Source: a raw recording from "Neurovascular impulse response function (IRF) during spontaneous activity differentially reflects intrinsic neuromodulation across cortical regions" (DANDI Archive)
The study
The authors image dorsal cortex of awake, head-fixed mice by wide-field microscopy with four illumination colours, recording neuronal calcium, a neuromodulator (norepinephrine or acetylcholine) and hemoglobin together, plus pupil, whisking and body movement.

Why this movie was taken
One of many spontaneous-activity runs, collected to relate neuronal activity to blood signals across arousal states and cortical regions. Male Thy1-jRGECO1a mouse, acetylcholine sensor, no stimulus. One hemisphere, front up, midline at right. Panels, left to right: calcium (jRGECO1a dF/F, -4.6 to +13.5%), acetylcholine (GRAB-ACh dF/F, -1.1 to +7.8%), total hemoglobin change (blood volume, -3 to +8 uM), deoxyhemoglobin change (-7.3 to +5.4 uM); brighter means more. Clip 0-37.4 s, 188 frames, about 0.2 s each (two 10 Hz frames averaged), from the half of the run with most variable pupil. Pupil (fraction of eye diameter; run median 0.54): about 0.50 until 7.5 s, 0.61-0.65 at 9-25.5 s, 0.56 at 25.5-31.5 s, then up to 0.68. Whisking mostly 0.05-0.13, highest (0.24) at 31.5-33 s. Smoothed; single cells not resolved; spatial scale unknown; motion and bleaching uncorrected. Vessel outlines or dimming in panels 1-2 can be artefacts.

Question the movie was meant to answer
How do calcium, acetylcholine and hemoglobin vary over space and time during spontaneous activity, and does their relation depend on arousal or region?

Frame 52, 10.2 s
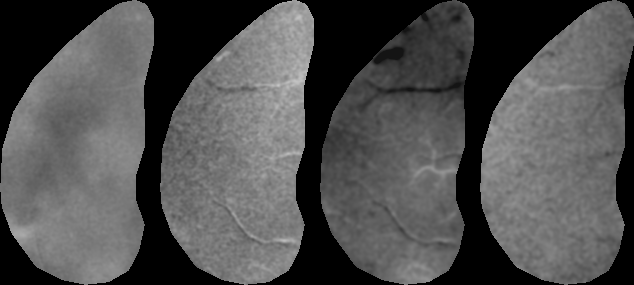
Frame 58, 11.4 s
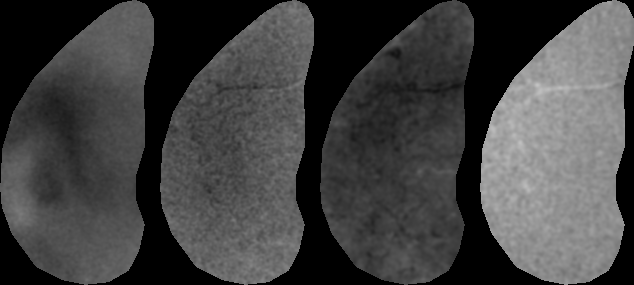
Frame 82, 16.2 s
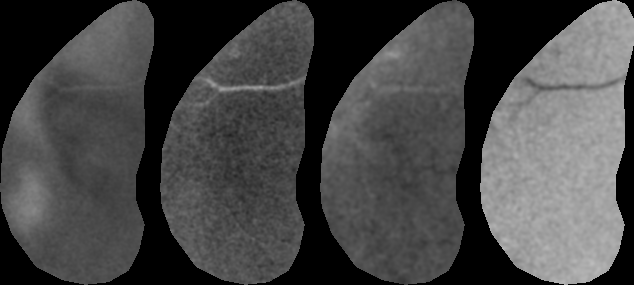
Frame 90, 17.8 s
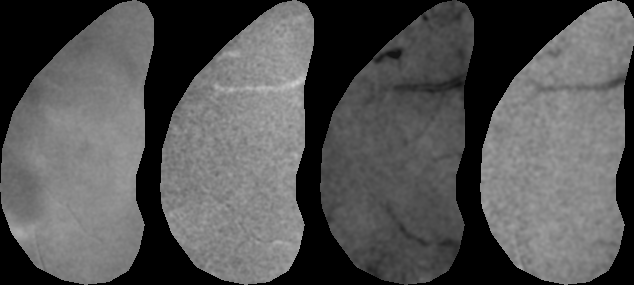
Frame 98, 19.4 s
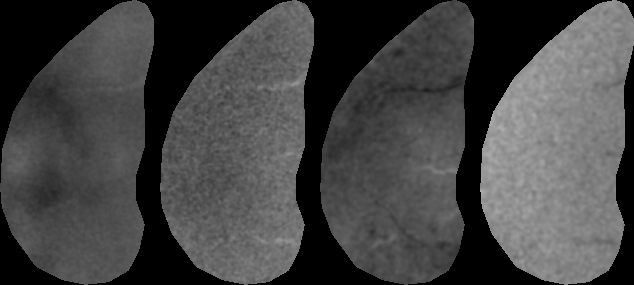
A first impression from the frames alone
One cortical patch repeatedly goes quiet first as broad waves end. Seen: calcium forms a trough in nearly the same patch as broad activity wanes or hollows out, at 10.2-10.6, 11.4, 19.4, 23.4, 27.6-27.8 and 35.4 s. At 33.0 s it is the dim centre of a ring of active cortex. It lies in front of the compact lateral trough at 28.8-29.8 s. The notes describe these troughs one at a time and do not identify a shared site. Inference: waves may have a fixed termination site, from which quiet spreads. This could be a somatosensory area with strong local inhibition, or one that loses thalamic drive early. At 33.0 s tissue blood volume is high, so residual absorption could deepen the hollow. At 11.4 and 19.4 s blood volume is low, so absorption cannot explain those troughs.

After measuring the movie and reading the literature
Recurring quiet cortical patch, but not quiet first
In a 37-second clip from one mouse, the same small patch of cortex repeatedly shows a local dip in neuronal activity, but it was among the first tenth of cortex to go quiet in only 1 of 10 fading waves there and in 0 of 7 in another recording of that mouse.

Some tests the idea needs could not be run: fall order over the full 10-minute run, atlas registration, a different hemoglobin correction from raw light, and imaging of inhibitory neurons. The decisive test that could be run came out against the claim.

The first reader proposed that a patch of anterolateral cortex behind the lateral frontal vein goes quiet first as broad calcium waves end. Of ten declines detected in this clip, the patch was in the first tenth of cortex to fall in one, in the first quarter in three, and late in six. Nine analysis settings gave average ranks of 0.43-0.63, where 0.5 is the middle. In the same mouse's other run it was early in none of seven. The measure can find an early patch: advancing this one by 0.6 s made it the map's earliest point. Four other mice cannot test this patch, since nothing was registered; their fall order was inconsistent.

What survives is narrower. A local trough does recur there: at 10.2-11.4, 27.6-27.8 and 35.4 s the calcium minimum lies at the patch, 1.3-2.3% dF/F below its surroundings at the sharpest frames. It is the densest trough site in the clip, 27 of 188 frames, but in only ten episodes. Three of the six named moments fail: at 19.4 and 23.4 s the minimum is elsewhere, though the patch dips about half a second earlier, and at 33.0 s the ring's centre is about 45 pixels away.

Could processing have made it? Motion is at most 0.1 pixel. Local calcium and blood volume are weakly positively related and the main troughs survive regression, except that 11.4 s weakens. Averaging two frames limits timing to 0.2 s, so shorter leads would be missed; smoothing blurs edges; the display floor hides depth at 27.6-27.8 s. A 37-second excerpt chosen for variable pupil may exaggerate a site that is ordinary over the run.

My reading, an inference, is ordinary independent fluctuation of a compact cortical unit. One result stands against it: troughs exceed surrogates that keep spectrum and covariance (map-wide p 0.012-0.025 at two thresholds). That excess vanishes at a third threshold, and at all three in the other run. Cause and area are untested.

The record does not mention this; the paper was not found. The nearest paper opened, PMC8385384, describes sensorimotor cortex as a terminus of activity flow in an adult mouse; preferred wave sites are also known under anaesthesia (PMC8055070). Only an unreplicated local trough is left as new.

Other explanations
1) Fixed termination site with quiet spreading outward (first reader), about 3%. For: early in 3 of 10 declines (8.8, 13.8, 18.0 s). Against: late in 6 of 10; 0 of 7 early in the other run; planted control detects an early patch.
2) Residual hemoglobin absorption, about 5% as main cause. Against: local calcium vs local HbT r=+0.24 (absorption predicts negative); Hb regressors explain 12%; troughs at 10.2-11.0, 27.6-27.8, 35.4 s stay at or below the 5th percentile. For: the 11.4 s trough weakens to the 13th percentile and 11.6 s to the 29th after regression; absolute calcium and HbT correlate 0.66, so slow contamination cannot be ruled out.
3) Genuine local quiet unit (asymmetric deactivation), about 8%. For: surrogate excess; skew 0.11 vs mask median 0.32. Against: skew is positive, excess threshold-dependent and absent in the other run (0.42 skew).
4) Chance clustering in one 37 s clip, about 7%: 10 episodes, site chosen after viewing.
5) Motion, vessel or processing artefact, about 2%: shift at most 0.1 px; patch lies off the large vein by eye.

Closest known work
Nearest: PMC8385384 (opened, passages): FLOW portraits of adult mouse wide-field calcium point to sensorimotor cortex, with lines near the somatosensory/primary motor boundary, as a terminus of activity during spontaneous movement. Same: awake-type spontaneous wide-field calcium, preferred regional ending of flow. Differs: terminus is where activity flows to, not where quiet begins; GCaMP6s. Left as new: only a recurrent local trough in one clip, not replicated in the mouse's other run.
PMC8055070 (opened, passages): anaesthetised voltage imaging; sources, sinks, saddles at preferred locations. Differs: anaesthesia, delta-band phase flow.
PMC5328594 (abstract opening only): recurring cortical activity motifs; troughs not mentioned in what was read.
PMC12632314 (abstract opening only): optogenetically induced local ON/OFF periods in awake mice; induced, not spontaneous.

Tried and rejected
Fixed-region 50% fall times: mixed order. Fall-rank maps at nine settings: never mostly early. Planted 0.6 s lead: detected. Trough density vs surrogates: excess at two thresholds in this clip, none at the third, none in the same mouse's other run. Trough phase vs global slope: p=0.24. Hemoglobin regression: most main troughs survive, 11.4 s weakens. Motion: at most 0.1 px. Fall order does have some consistency in this clip (between-event r=0.38), with the earliest mean rank at (208,104), medial-posterior, not the patch; 0.18 in the other run. Not possible here: full 6000-frame run, atlas registration, alternative raw hemoglobin correction, inhibitory-neuron imaging.

